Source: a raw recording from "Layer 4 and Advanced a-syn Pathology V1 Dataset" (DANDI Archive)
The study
Alpha-synuclein preformed fibrils, which seed Lewy-like aggregates, were injected into mouse primary visual cortex (V1), and neuronal calcium was imaged there in vivo: layer 4 at 3-6 months after injection, and another mouse line at an advanced stage.

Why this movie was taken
It is one of many recordings collected to follow neuronal activity over time after injection. It is a visual stimulation run (DG, read as drifting gratings) in a live Scnn1a-Cre:GCaMP8s mouse at 4 months; the file does not say whether this mouse got fibrils or was a control. GCaMP8s, mainly in layer 4 excitatory neurons, brightens when they fire; it does not label aggregates. Left: fluorescence, fixed contrast. Right: dF/F of the same field against each pixel's 30th percentile in the clip, 0% black to +102% white; fine speckle is noise and embossed edges are tissue motion. The clip is a 59.6 s excerpt (raw frames 236-835 of 1500, 10 Hz), 4 raw frames averaged per movie frame (0.4 s), rigidly aligned and smoothed, so faster events are blurred. Stimulus times, depth and scale are not given; bleaching is uncorrected.

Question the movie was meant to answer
Which cells, if any, change in fluorescence during the run, when, and are any changes shared or separate across the field?

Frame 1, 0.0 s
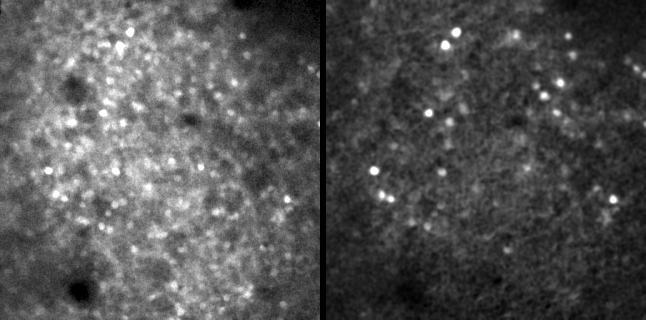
Layer 4 excitatory neurons of mouse primary visual cortex are the main labelled cells here. They receive thalamic input and, with recurrent excitation from one another and local inhibition, pass visual signals mostly to layer 2/3. When a neuron spikes, calcium enters through voltage-gated channels, GCaMP8s binds it and brightens, and the signal fades as pumps clear the calcium. In mouse V1 generally, individual neurons prefer particular grating orientations and directions, with neighbours only weakly clustered by tuning [PMC4974656], so a drifting grating should recruit a scattered subset. The run probes which cells join in and when; in the wider study, fibril-seeded alpha-synuclein aggregates might alter that recruitment, but this animal's treatment is unknown and aggregates are not labelled.

At this moment somatic activity is sparse but the shared signal is already up. Many small somata glow in the fluorescence view, yet only a dozen or so stand well above their own low level in dF/F, including a close pair and several isolated cells, while others rise faintly. Some bright somata barely register in dF/F, so resting brightness, probably reflecting expression or focus, is not activity. Neuropil stands about a quarter above its clip baseline across the whole field, so dendrites, axons and out-of-focus cells are probably also active. The dark unlabelled patches are probably blood vessels, and whether a grating is on cannot be told.

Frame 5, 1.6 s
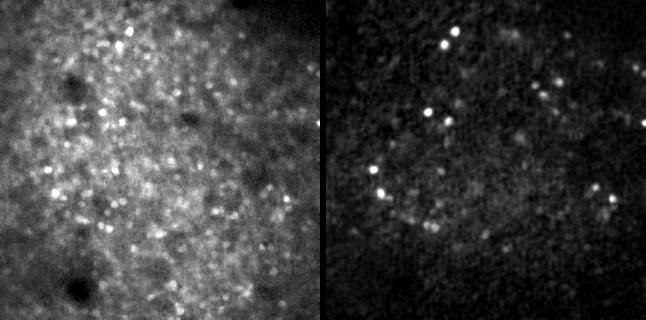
The layer 4 network is now separating into a falling shared signal and cells that keep their own timing. The diffuse neuropil signal peaks at about 0.4 s, then drops across the whole field, from roughly 35% above baseline to about 12% by 1.6 s. This probably reflects less summed calcium in dendrites, axons and out-of-focus cells as a shared input or brain-state drive wanes, though a small focus or blood-volume change could contribute.

Against that decline, the upper close pair and two isolated somata stay strongly active and even brighten, which suggests repeated spiking, although indicator decay also prolongs the signal. A neighbour of one of these cells brightens steadily. In the pair lower on the same side, one soma strengthens while its partner fades. On the opposite side, one cell rises beside an already active one, while several in the cluster above dim. Adjacent neurons moving in opposite directions argue for cell-specific inputs or tuning.

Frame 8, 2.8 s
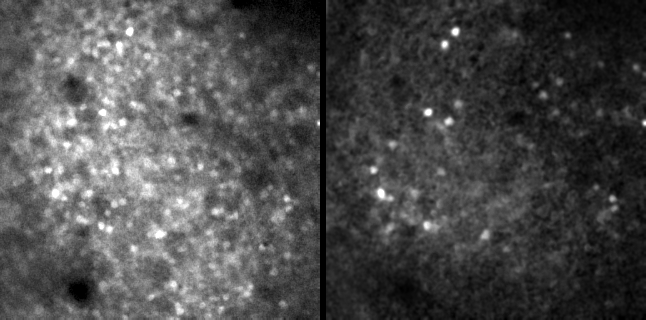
The layer 4 network switches from decline to a fresh shared rise. Neuropil calcium keeps falling to about 2.4 s, then jumps within one 0.4 s step at 2.8 s across the whole field, by about a sixth overall and most on the left half. This fast onset after a slow decay fits many dendrites, axons and out-of-focus cells being driven together, perhaps by a grating onset or a change in arousal, though neither can be confirmed. The vessel-like patches brighten by a similar fraction, so scattered light from surrounding cells reaches them or the whole image briefly changed in brightness or focus; the left-sided gradient argues against a purely uniform change.

Individual neurons do not simply follow this rise. On the left, the upper of two strong somata fades throughout, probably clearing calcium as its spiking wanes, while the one below dips and then rebrightens about as much as its surroundings. In the lower pair, one soma brightens beyond the neuropil while its partner weakens against it; another cell nearby also rises. Most of the active cells on the opposite side fade. The shared input therefore seems to recruit only some somata strongly.

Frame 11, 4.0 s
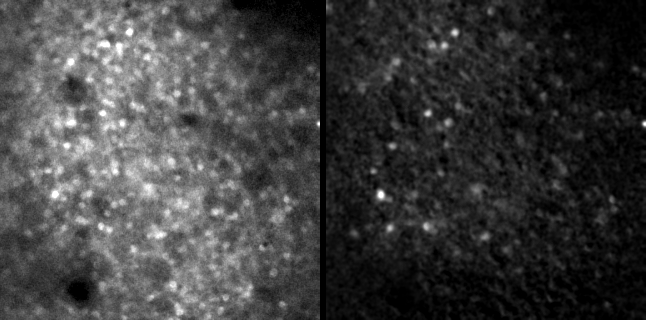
The layer 4 network loses part of its shared drive soon after it appeared, and activity passes partly to a different set of neurons. Neuropil calcium falls by nearly half at 3.2 s, partly recovers at 3.6 s, mostly in the upper left, and dips again at 4.0 s, without returning to its 2.4 s low. This looks like flickering drive more than one brief burst. The grainy, embossed texture now shows tissue motion, so part of the quick rise and fall could be axial movement.

Somata change on separate schedules. The upper pair fades, while a soma beside it appears by 3.6 s along with another nearer the upper-left vessel-like patch. The central pair holds until 3.6 s, then dims. A cell to their left peaks at 3.2 s and wanes, while another lower down brightens by 3.6 s. The brightest soma on that side stays high, probably still firing. A broad, soft focus in the lower middle also becomes visible by 3.6 s, perhaps an out-of-focus neuron.

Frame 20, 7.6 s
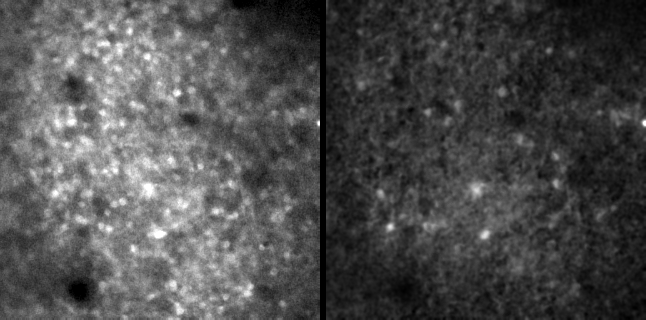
The layer 4 network is driven together once more, goes quiet, then takes another abrupt shared drive. Neuropil calcium jumps at 4.4 s to as high as at 2.8 s, declines over about two seconds to a low at 6.4 s, stays low apart from a small lift at 6.8 s, then jumps by 7.6 s, most strongly in the lower half. Single-step rises have now come three times, which makes synchronized input or a brain-state fluctuation more plausible than one movement. Their gradients differ, however, with the 2.8 s rise favouring the left side, so changes in focus or tilt are not excluded.

During the lull, the upper active cells fade and the brightest left soma declines after 5.2 s, probably clearing calcium as firing wanes. A low-lying soma flares at 5.2 s and is nearly gone by 6.4 s, consistent with a brief burst of spikes while shared activity was falling. The lower-left soma instead dims, then recovers by 7.2 s, before the neuropil jump. At 7.6 s, the broad central focus and a lower-middle soma strengthen with the surge, while the formerly brightest left soma does not rebound.

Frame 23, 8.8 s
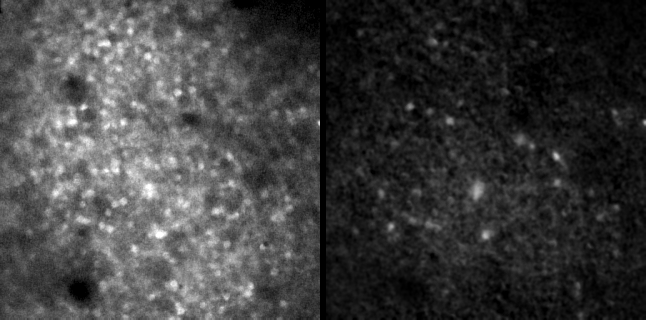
The layer 4 network loses its shared drive over about a second and a half, and a small group of neighbouring neurons takes over in staggered order. Neuropil calcium drops by a third at 8.0 s, steadies at 8.4 s and is down to about half its 7.6 s level by 8.8 s, so this surge decays in steps.

In the group above and left of the broad central focus, two somata brighten by 8.0 s as the neuropil falls. One fades by 8.4 s while the other holds and dims only slightly. A soma farther below them, which had already flared at 3.2 s, brightens again at 8.0 s and has almost gone by 8.8 s, consistent with a short burst of spikes. Another, just left of the group, is faint until 8.4 s and strongest at 8.8 s. These offsets probably reflect different inputs or tuning, though local recurrent excitation could contribute.

Elsewhere, the lower-middle and lower-left somata fade, probably clearing calcium, while one on the right strengthens. The central focus persists; its stretched outline may be tissue motion.

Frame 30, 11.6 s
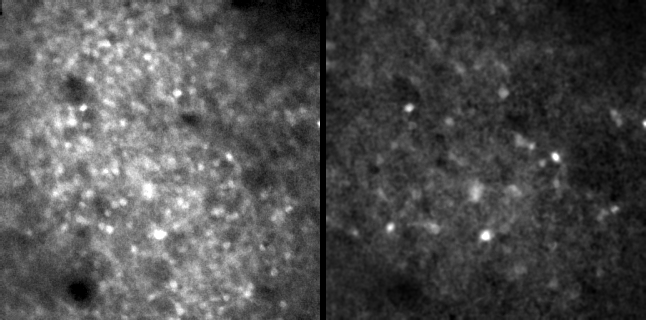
The layer 4 network passes through another lull and is driven again, this time with neuropil calcium staying raised. Neuropil reaches a shallow low around 9.2-9.6 s, jumps by 10.0 s, dips slightly at 10.8 s, and is higher still at 11.6 s, about a quarter above baseline. Its abrupt rises have come at irregular spacings of about 1.6 to 3.2 s, which could reflect grating onsets, a slow cortical rhythm or movement; without stimulus times these cannot be separated.

Neurons join with different durations. The lower-middle soma and the one on the right dim in the lull, brighten strongly by 10.4 s and hold, so they probably keep spiking. A soma near the small central vessel-like patch is up with the neuropil at 10.0 s, peaks at 10.4 s and fades over the next 0.8 s, more like a short burst. The soma beside the upper-left vessel-like patch is weak at 10.4 s and climbs until 11.6 s, while the lower-left soma strengthens last. The shared rise thus accompanies both early and delayed recruitment, probably reflecting different tuning or inputs. The broad central focus persists throughout.

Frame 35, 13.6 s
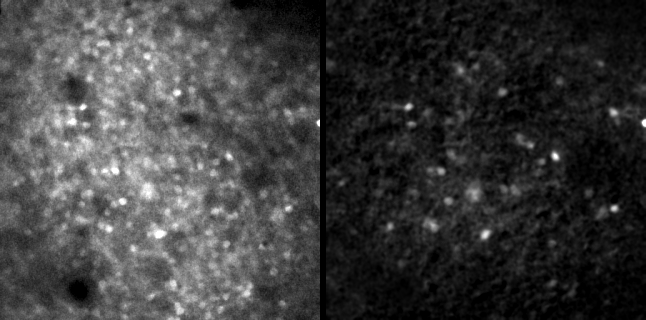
The layer 4 network lets its partly sustained shared drive go in steps while the set of active neurons turns over. Neuropil calcium falls by 12.4 s, recovers modestly at 12.8 s mainly in the lower middle, then drops to a low at 13.6 s. The embossed texture at that point shows tissue motion, so part of the final drop, and of the dimming of several somata with it, may be a focus shift.

The lower-left soma fades steadily from 11.6 s, even through the 12.8 s recovery, so its firing probably waned. The lower-middle soma instead dips and rebounds with the neuropil. The soma near the small central vessel-like patch flares again at 12.0 s and fades by 12.8 s, like a second short burst. Cells left of the broad central focus brighten by 13.2 s, and two near the far-right side strengthen, one from 12.0 s and one later. The strong right soma stays active throughout. Separate inputs or tuning probably set these schedules.

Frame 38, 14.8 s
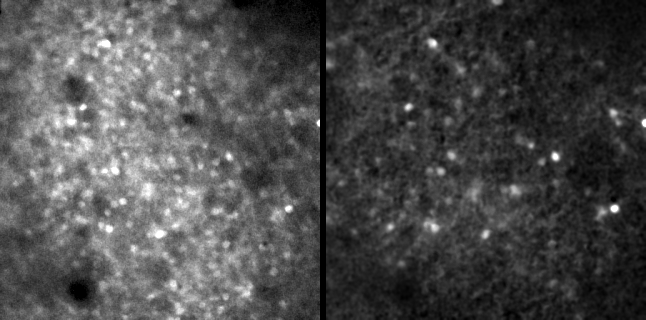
The layer 4 network climbs out of its lull more gradually this time and recruits a new neuron late in the rise. Neuropil calcium lifts slightly at 14.0 s, is clearly up by 14.4 s, first in the lower middle, and by 14.8 s extends into the upper-left part. Tissue motion at 14.0-14.4 s may distort this sequence.

A soma near the top, above the upper-left vessel-like patch, goes from inconspicuous at 14.4 s to among the brightest at 14.8 s. Its neighbours show no matching jump, so a burst of spikes fits better than a focus shift. The soma up and left of the broad central focus strengthens by 14.0-14.4 s and holds, and the strong far-right soma brightens further.

The lower-middle soma, which had tracked earlier neuropil rises, now fades, and the long-persistent central focus weakens too. Shared drive therefore does not recruit a fixed set of cells; changing stimulus, adaptation or inhibition could explain the switch.

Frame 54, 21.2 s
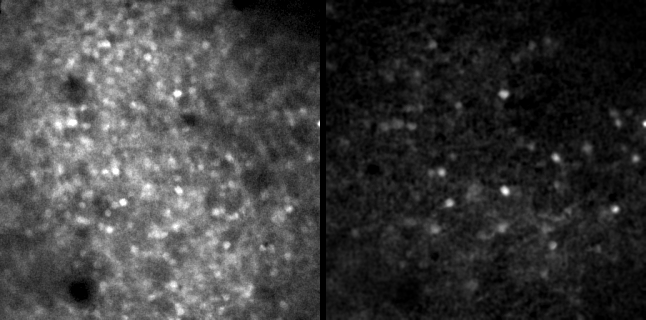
The layer 4 network holds its shared drive longer than before, then lets it go while activity passes to other neurons. Neuropil calcium fluctuates at a moderately raised level, with high points at 16.4 and 19.2 s across the field, then declines over two seconds to about a tenth above baseline at 21.2 s.

The soma near the top that flared at 14.8 s peaks at 15.2 s and has faded by 17.2 s, like a burst, but it brightens again at 19.6 s, so it was recruited at least twice. In the pair left of the broad central focus, the left soma leads at 16.0 s, but its partner dominates from 17.6 s. A cell above them flares at 18.0 s and is nearly gone by 20.4 s. The soma near the small central vessel-like patch builds up to 16.8 s, drops briefly at 17.6 s, then climbs to 20.4 s, so its firing probably came in two waves. One right of the central focus brightens sharply at 20.0 s while neuropil falls, arguing for cell-specific drive. A row of adjacent somata below the upper-left vessel-like patch also joins around 20.0 s. The strong far-right soma fades by 17.2 s and recovers at 19.2 s, suggesting renewed firing.

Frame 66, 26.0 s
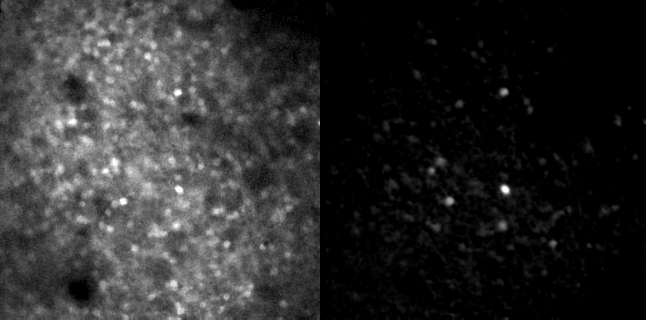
The layer 4 network keeps receiving brief shared drives while a few neurons sustain activity across them. Neuropil calcium drops to baseline at 21.6 s, lifts slightly at 22.0 s, and dips again at 22.8, 24.4 and 26.0 s, with rises at 23.6 and 25.2 s; the 26.0 s low is just below baseline. Tissue motion may exaggerate the 23.6 s rise.

The soma right of the broad central focus stays bright throughout, so it probably keeps spiking. The one near the small central vessel-like patch strengthens further by 22.8 s, even as neuropil falls, then slowly fades after 23.6 s. Across that patch, a neighbouring pair appears at 23.6 s, peaks at 24.0 s, still stands out during the 24.4 s dip, then wanes, like a delayed burst.

In the pair left of the central focus, the right partner fades by 22.8 s; the left alone recovers by 25.2 s, joined at 26.0 s by a soma just above. Such turnover between neighbours again favours cell-specific tuning or inputs over shared drive alone.

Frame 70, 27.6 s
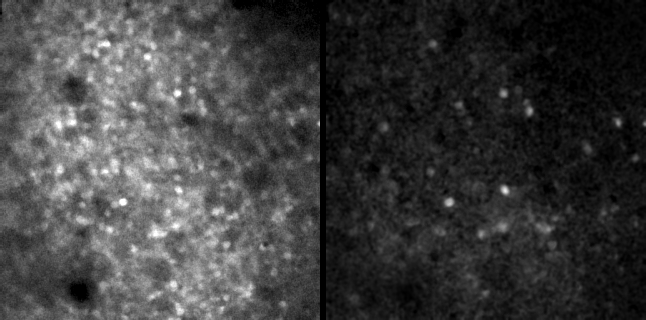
The layer 4 network sinks into its deepest lull so far, then is driven together again. Neuropil calcium falls to about 5% below baseline at 26.8 s and stays low at 27.2 s before rising across the field by 27.6 s. The rise is graded, from about 5% at the top to about 20% in the lower part, much like the 7.6 s surge; synchronized input could be stronger there, though a tilt in focus could produce the same gradient.

During the lull, the neighbouring pair beside the small central vessel-like patch flares again at 26.4 s and dims by 26.8 s, which fits a second short burst outside the main surge. The brightest soma, right of the central focus, fades gradually through 27.2 s, probably clearing calcium as firing slows, and rebounds no more than its surroundings. The strong soma to its left also dims but rebrightens sharply at 27.6 s, exceeding the surrounding rise, so it probably fires again. The soma that joined at 26.0 s vanishes by 26.4 s, while a lower-middle neighbour appears and strengthens. The common drive thus still recruits cells unequally.

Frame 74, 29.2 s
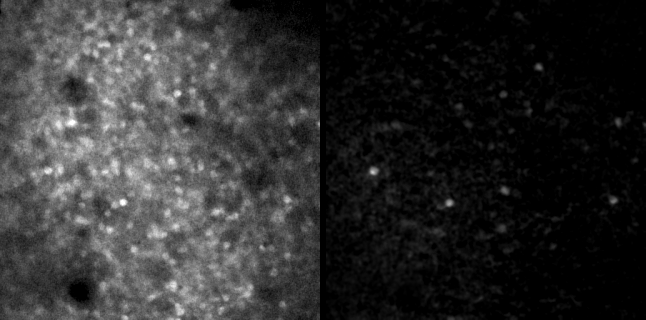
The layer 4 network loses the drive that arrived at 27.6 s, and three widely separated neurons become active as the shared signal collapses. Neuropil calcium holds until 28.0 s, slips slowly to 28.8 s and is almost absent at 29.2 s, most completely on the right side. That uneven final drop probably mixes reduced summed activity with a tilt or focus shift.

The soma left of the broad central focus keeps brightening to 28.0 s, after the neuropil has stopped rising, then fades from 28.4 s, so its renewed firing was probably brief. Its neighbour to the right also holds to 28.0 s and declines from 28.4 s, and the lower-middle group fades with the neuropil, probably as calcium is cleared.

Meanwhile, a far-left soma, one on the right and another near the top emerge together at 28.8 s and strengthen by 29.2 s. Their rise against the falling background favours cell-specific spiking, perhaps from shared tuning or release from inhibition.

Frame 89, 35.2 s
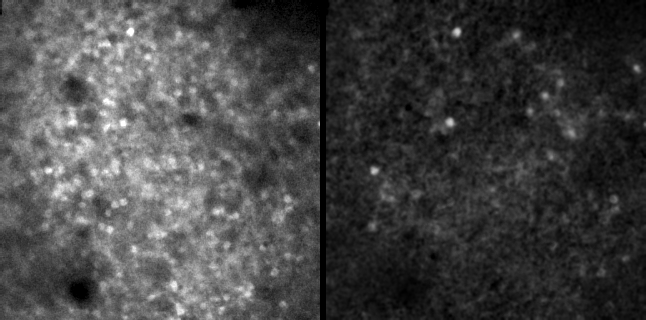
The layer 4 network stays quiet for longer than in any earlier lull, then wakes in a few neurons before the shared drive returns. Neuropil calcium sinks to about 12% below baseline at 31.6 s, flickers up briefly at 32.0 s, and stays near or below baseline until 34.4 s. The shared surges are therefore not on a steady cycle.

The far-left soma stays bright throughout, so it probably keeps spiking without shared drive, while the soma left of the broad central focus fades by 31.2 s. An elongated soma on the right emerges by 32.0 s and persists. By 34.4 s, one near the top, one between the two upper vessel-like patches and one right of the central patch stand out. At 34.8-35.2 s neuropil rises across the field; the first two strengthen, while the third dims as its neighbour brightens. Several of these cells, including the far-left one and the one near the top, were among those active at the start, so part of an earlier group is being recruited again. Early recruitment probably reflects stronger or better-matched inputs; a focus shift may add to the final broad rise.

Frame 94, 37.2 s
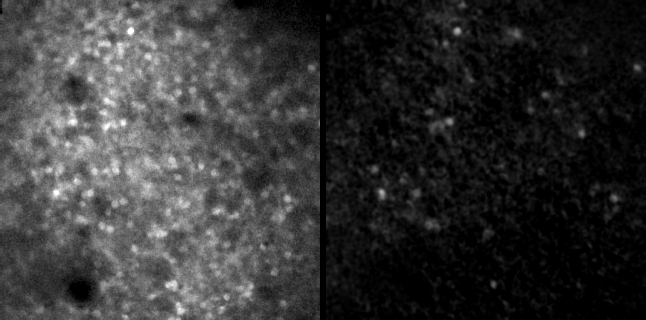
The layer 4 network holds its returned shared drive for about a second, then loses it while neighbouring neurons hand activity over. Neuropil calcium stays raised through 36.0 s, falls from 36.4 s and is low by 37.2 s, nearly absent in the lower right but still about 5% above baseline elsewhere. The embossed texture late on suggests that motion or a tilt in focus exaggerates this uneven drop.

On the left, the long-active soma fades, probably as firing wanes and calcium clears, while one just below it appears by 35.6-36.0 s and is strongest at 36.8-37.2 s, as the neuropil drops. A soma to that cell's right rises to a peak at 36.0 s and then fades, more like a short burst. On the right, a broad patch below and right of the central vessel-like patch dims as a compact soma at its edge emerges at 36.0 s and persists. These opposite changes over short distances favour cell-specific inputs or tuning. The soma between the upper vessel-like patches declines gradually; the one near the top holds to 36.8 s, then dims.

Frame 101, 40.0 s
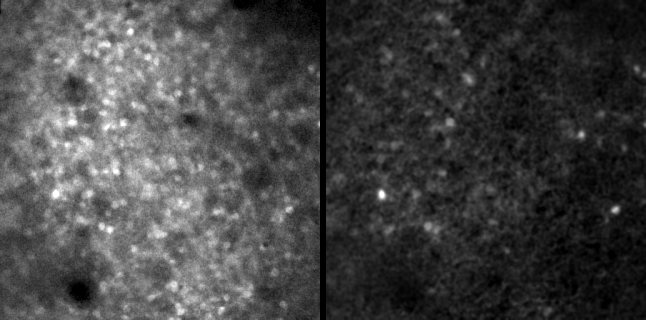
The layer 4 network drops to a deeper lull, then a few neurons fire as the shared drive returns in steps. Neuropil calcium falls a few percent below baseline at 37.6-38.4 s, lifts at 38.8 s, more in the upper half than the lower, dips at 39.2 s, and is raised across the field by 40.0 s. A change in brightness or focus may add to so uniform a loss, although somata stay distinct.

The left soma that took over at about 36 s dims in the lull but never vanishes, then exceeds its earlier level from 38.8 s and holds, so it probably resumes spiking. An elongated soma between the upper vessel-like patches is faint at 38.4 s, bright from 38.8 s, strongest around 39.2-39.6 s, and only partly dimmed by 40.0 s, so it probably keeps firing for more than a second. The rounder soma below it recovers only at 39.6-40.0 s, with the neuropil.

Toward the lower right, one soma fades while its neighbour just below appears by 38.8-39.2 s and strengthens to 40.0 s, another local handover that favours cell-specific input.

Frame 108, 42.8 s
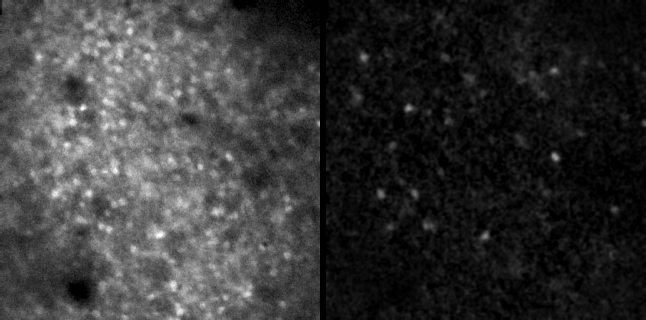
The layer 4 network loses half its shared drive, takes a weaker one, and a dispersed set of neurons fires with it. Neuropil calcium falls by 40.4 s, recovers at 41.2 s, mainly on the left and centre, then drifts down to about 7% above baseline at 42.8 s. Embossed texture at 41.6-42.4 s shows motion, but separate soma timings argue against movement alone.

The long-active left soma holds to 41.2 s and then dims, probably clearing calcium as firing wanes. Its right-hand neighbour brightens sharply by 41.6 s, holds to 42.4 s, then fades. A lower-middle soma and one right of centre begin at 41.2 s and are strong by 41.6 s; both hold to 42.4 s. The soma beside the upper-left vessel-like patch also appears at 41.2 s and outlasts the small neuropil rise, and another above it joins by 42.4 s, favouring cell-specific input.

The elongated soma between the upper patches stays moderately bright and strengthens again around 41.6-42.0 s before fading, so its activity spans several seconds with renewed firing.

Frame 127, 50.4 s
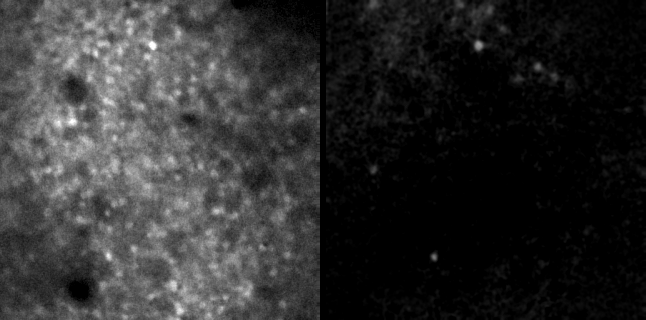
The layer 4 network sinks into its deepest lull yet, then begins to recover in the upper field. Neuropil calcium is still weakly present at 44.0 s, mainly toward the lower right, slips below baseline at 44.4 s, collapses at 45.6 s and lies roughly 10-20% below baseline everywhere until 48.4 s. The tissue's fine structure stays unchanged, which argues against a large depth shift, so reduced shared activity probably contributes; a brightness change could exaggerate so uniform a loss.

On the way down, the soma beside the upper-left vessel-like patch flares at 44.0 s, then fades. On the right, the bright soma wanes as one below it brightens by 44.0 s and another between them by 45.2 s, a local handover.

One soma just above the large lower-left vessel-like patch appears at 44.4-45.2 s and is the only one clearly active through the lull, so it probably keeps spiking without shared drive. Motion blurs the partial return at 49.2 s. By 50.4 s, upper neuropil rises modestly, while a top soma flares far beyond it, with a few weaker cells nearby.

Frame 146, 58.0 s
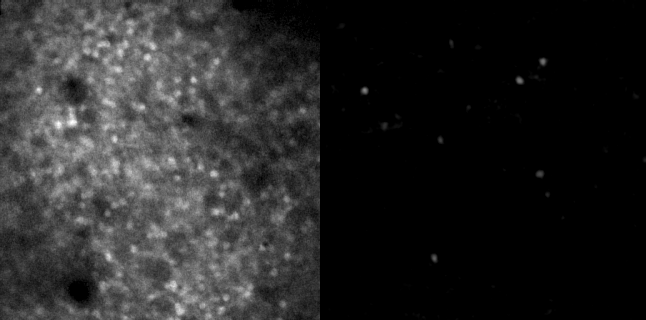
The layer 4 network recovers with a drive that begins in the upper field, then returns to sparse firing. Neuropil calcium lifts at 50.8 s, about twice as much in the upper half as in the lower, and the lower part falls back by 51.6 s. The top soma peaks at about 51.2 s, and a group to its right, a far-left soma and one on the right brighten. The far-left cell, the right cell and one of the upper group are the same three that emerged together at 28.8 s, so they may share input. By 52.8 s neuropil calcium is raised everywhere, though a brain shift accompanies this; it is gone by 53.6 s, flickers at 54.4 s and is below baseline from 55.2 s.

The top soma fades from 52.4 s, probably clearing calcium, while the leftmost cell of the group stays active to 58.0 s. Its upper neighbour gives way by 55.6 s to what seems an adjacent soma. Right of centre, a lower soma strengthens by 55.6 s, then hands over to the one above. The soma above the lower-left vessel-like patch nearly vanishes by 55.6 s but returns in the lull, again favouring separate inputs.

The troughs here are shallower than at 46-48 s, so steady bleaching alone cannot explain the deepest lull.

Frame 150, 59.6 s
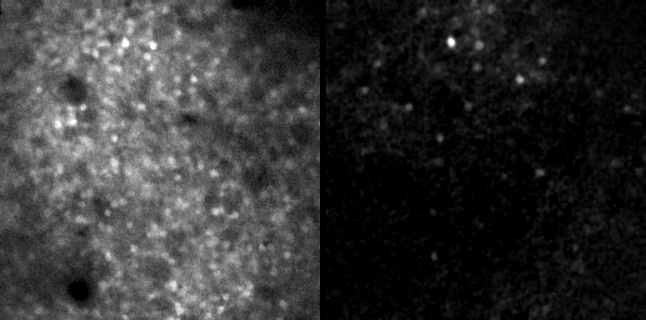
The layer 4 network again wakes in a few upper-field neurons before shared drive begins to return. A top soma is barely active at 58.0 s, bright by 58.4 s and still strengthening at 59.6 s, so it probably fires repeatedly. It is not the cell that led the previous recovery: that one is its right-hand neighbour, which now climbs only gradually from 58.8 s. The upper field thus wakes early again but through a different leading cell. Neuropil calcium lifts only at about 59.2 s, clearly by 59.6 s, mainly in the upper field and faintly on the lower right. Some cells may receive earlier or stronger input, though whether they drive the others cannot be told.

The soma just right of and below the upper-left vessel-like patch peaks at 58.8 s and fades as the neuropil rises, like a short burst. The far-left soma and the one above the lower-left vessel-like patch dim, probably clearing calcium.

The clip ends with both shared fluctuations and separately timed cells, but without stimulus times or treatment, neither gratings nor alpha-synuclein can be linked to them.

